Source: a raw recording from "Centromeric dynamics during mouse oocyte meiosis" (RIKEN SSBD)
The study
The project collects confocal time-lapses of mouse oocytes in meiosis, concerning SUMO, PIAS ligases, Sgo2 and PP2A at centromeres, and centromeric cohesion. The set includes oocytes with and without Sgo2, expressing either a CENP-C fusion or a fusion that carries a dominant-negative PIAS1.

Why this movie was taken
It is one recording of many, of a Sgo2+/+ oocyte expressing mNeonGreen-CENP-C without the PIAS1 part. It is one of two recordings in its session, probably consecutive parts. Left panel: fluorescence, a maximum projection of 21 planes 1.2 µm apart, so depth is lost and objects at different heights can overlap. Green is mNeonGreen-CENP-C, which targets kinetochores; magenta is H2B-mCherry, which marks chromosomes. Right panel: transmitted light, middle plane only. The field is 30 µm wide (0.068 µm per pixel). There are only 3 frames, about 1.79 min apart, from 0 to 3.59 min. The meiotic stage at the first frame is not recorded. Jumps of the whole field are probably microscope re-centring. Images are smoothed, with gamma 0.8 and fixed contrast per channel; bleaching is uncorrected.

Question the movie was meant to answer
Where are the chromosomes and the CENP-C signal in this oocyte, and does their arrangement change during these few minutes?

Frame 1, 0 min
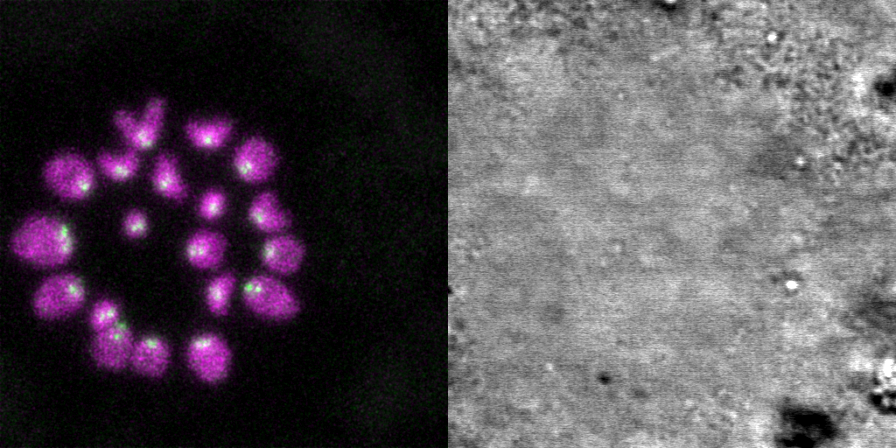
This mouse oocyte is in a meiotic division, most likely meiosis I, with its chromosomes fully condensed and individually separate. Mouse chromosomes carry the centromere near one end. There CENP-C, an inner kinetochore protein, links centromeric chromatin to the microtubule-binding layer. From other work, Sgo2 recruits PP2A to centromeres and protects cohesin there in meiosis I, so sisters stay paired until meiosis II (PMC5612927). This Sgo2+/+ oocyte, without the PIAS1 fusion, provides the baseline for whether chromosomes and kinetochores hold their places.

About 19 H2B-marked bodies form a ring roughly 19-20 µm across, with a few lying inside it. Allowing for overlap, that fits the 20 bivalents of meiosis I. Most outer chromosomes hold their CENP-C spots, single or in close pairs, on the inward edge while their arms point outward; one is V-shaped with CENP-C at its apex. The ring probably surrounds a spindle seen nearly end-on, though the spindle is unlabelled. In an Sgo2-/- oocyte of the same project, bivalents seen end-on show these inward pairs, which spread to opposite ends as the plate turns side-on. The close pairs here are therefore probably homologous kinetochores facing opposite poles and stacked by projection, rather than sisters. The wide ring resembles the prometaphase belt, in which chromosomes sit on the rim of the spindle equator (PMC12457643). A meiosis II plate seen end-on is less likely but not excluded.

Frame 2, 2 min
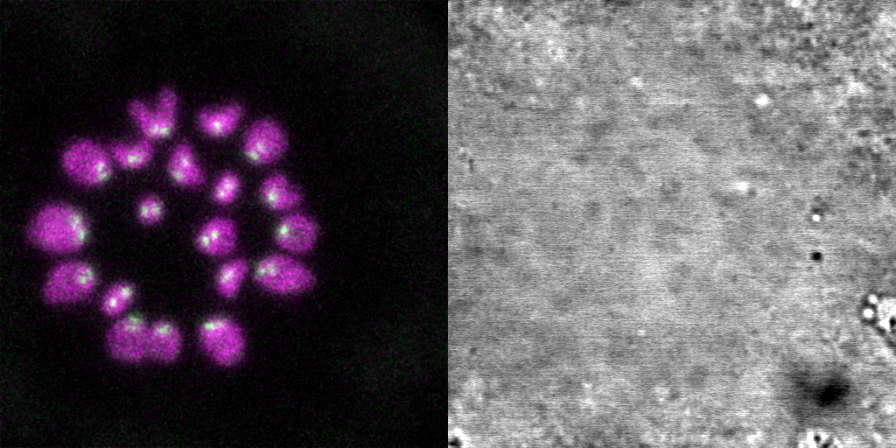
The chromosomes keep their arrangement: all 19 or so H2B bodies can be matched, and CENP-C stays on the inward edges of most outer ones. The whole set shifts together by about 1.3 µm, by re-centring or spindle drift, and most chromosomes depart from that by only about 0.2 µm, the largest by about 0.6 µm. One large chromosome at the bottom of the ring backs away from its small neighbour by about 0.5 µm.

The visible change is in CENP-C pairs. On that small chromosome, the spots go from roughly 0.5 to 1.1 µm apart, toward opposite ends of the body, and several inner chromosomes also show clearer pairs. CENP-C spreads further along one shared diagonal on 16 of 19 chromosomes, with no overall change across it. H2B lengthens the same way on some inner chromosomes. A common axis suggests that the whole spindle tilted slightly, unstacking kinetochores that face opposite poles; bivalents in the Sgo2-/- oocyte spread their pairs along a common axis when their plate turns. However, the diagonal matches the set's drift, so movement during the z-stack could mimic it. Microtubule pulling could add to the stretch on single chromosomes, but need not give all of them one direction. No chromosome visibly splits, though separation along the viewing axis would be hidden.

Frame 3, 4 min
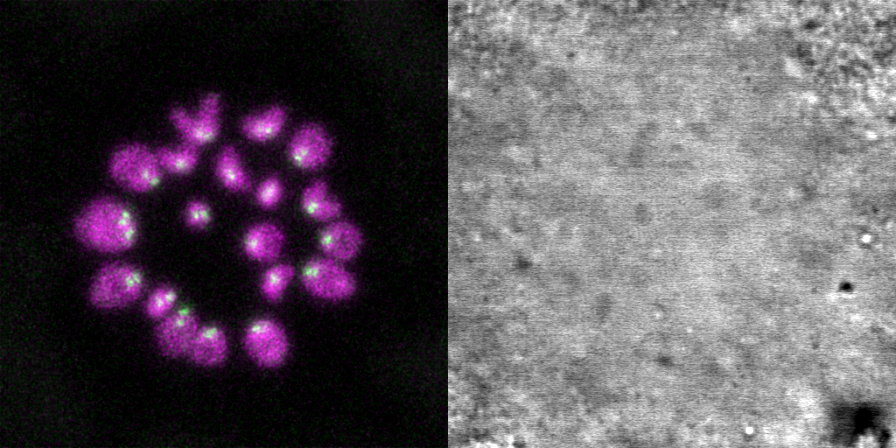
The chromosome set holds its arrangement to the end of the recording. All 19 or so H2B bodies move about 3 µm together; fine structure in the transmitted light shifts weakly the same way, so re-centring or whole-oocyte movement is likelier than spindle drift alone. The ring narrows by only about 2%, which a slight tilt could produce. Most chromosomes keep their relative places within about 0.5 µm. The large one at the bottom of the ring moves about 0.7 µm back toward its small neighbour, undoing most of its earlier retreat.

Most of the wider CENP-C pairs noted at 2 min did not last. On the small lower-left chromosome the spots close from about 1.1 to 0.7 µm, and on several inner chromosomes they close up or merge; a few outer pairs stay open. Progressive sister or homologue separation therefore does not explain the earlier widening. Reversible spindle tilt fits best, because the spread shrinks along the same shared diagonal; motion during the z-stack or fluctuating kinetochore tension remain possible.

CENP-C still sits on the inward edges of most outer chromosomes, and at the bottom one spot lies at the outer limit of the H2B signal, perhaps where microtubules pull. The largest body shows three spots, more than one sister pair should have, which fits a bivalent or two overlapping chromosomes. All this fits bivalents held on a spindle between major transitions, but under four minutes of projection cannot fix the stage or test Sgo2's role.

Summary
In this Sgo2+/+ oocyte, condensed chromosomes hold a stable arrangement, probably on a meiosis I spindle seen nearly end-on. CENP-C marks the inner kinetochore, the base for microtubule attachment. In other work, Sgo2 protects centromeric cohesin by recruiting PP2A (PMC5612927).

At 0 min, about 19 H2B-marked bodies form a ring roughly 19-20 µm across, with several inside it. That fits 20 bivalents, allowing for overlap. Most outer chromosomes hold CENP-C on their inward edge and point their arms outward. Bivalents of an Sgo2-/- oocyte in the same project look alike end-on, and three other Sgo2+/+ oocytes of this session carry bivalents with CENP-C at opposite ends.

By 1.8 min, the set has shifted together by about 1.3 µm, and CENP-C spreads along one shared diagonal on most chromosomes, from about 0.5 to 1.1 µm on one small chromosome. By 3.6 min, the set has shifted about 3 µm more, that pair has narrowed to about 0.7 µm, and several others have closed. The set therefore shows no progressive separation. A small reversible spindle tilt is the simplest reading. Re-centring, whole-oocyte movement or spindle drift could explain the shared shifts.

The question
The movie answers this clearly for position in projection, but only partly for the biology. All three frames show the chromosomes in a ring with several inside, and CENP-C on the inward edges of most outer ones. The arrangement does not change: neighbours stay neighbours, relative shifts are mostly within about 0.5 µm, and the ring narrows by only about 3% overall. CENP-C spacing varies, widening on most chromosomes between 0 and 1.8 min and largely narrowing by 3.6 min. Comparison with the other oocytes favours meiosis I and homologous kinetochores stacked in projection, but lost depth leaves both unproven. One control oocyte cannot test Sgo2 or PIAS1.

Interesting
1. The smallest H2B bodies lie mostly inside the ring and larger ones around it, in all frames (rank correlation 0.6 to 0.8). Small chromosomes take the centre of the plate in several animals with very unequal chromosomes (PMC6341045). Alternatively, in mouse meiosis I, bivalents moving to the inner equator stretch earlier than outer ones (PMC12457643), and a stretched bivalent seen end-on would look small. Confidence is good for the pattern and low for the cause. Measuring volumes in the original stacks, with chromosome-specific probes, would test it.

2. CENP-C pairs widen and then narrow along one common axis, which suggests a rocking spindle more than independent kinetochore tension. Confidence is moderate, since motion during the z-stack could mimic it. Faster 3D tracking with labelled microtubules, before and after low-dose nocodazole, would separate these.

3. On one chromosome at the bottom of the ring, CENP-C sits at the inward limit of the H2B signal in every frame. The chromosome moves away from its small neighbour by about 0.5 µm and then most of the way back. Microtubules may be pulling its centromere. Confidence is low to moderate, because another chromosome's kinetochore could overlap it. Single-plane analysis, and depolymerising microtubules to see whether it retracts, would test this.

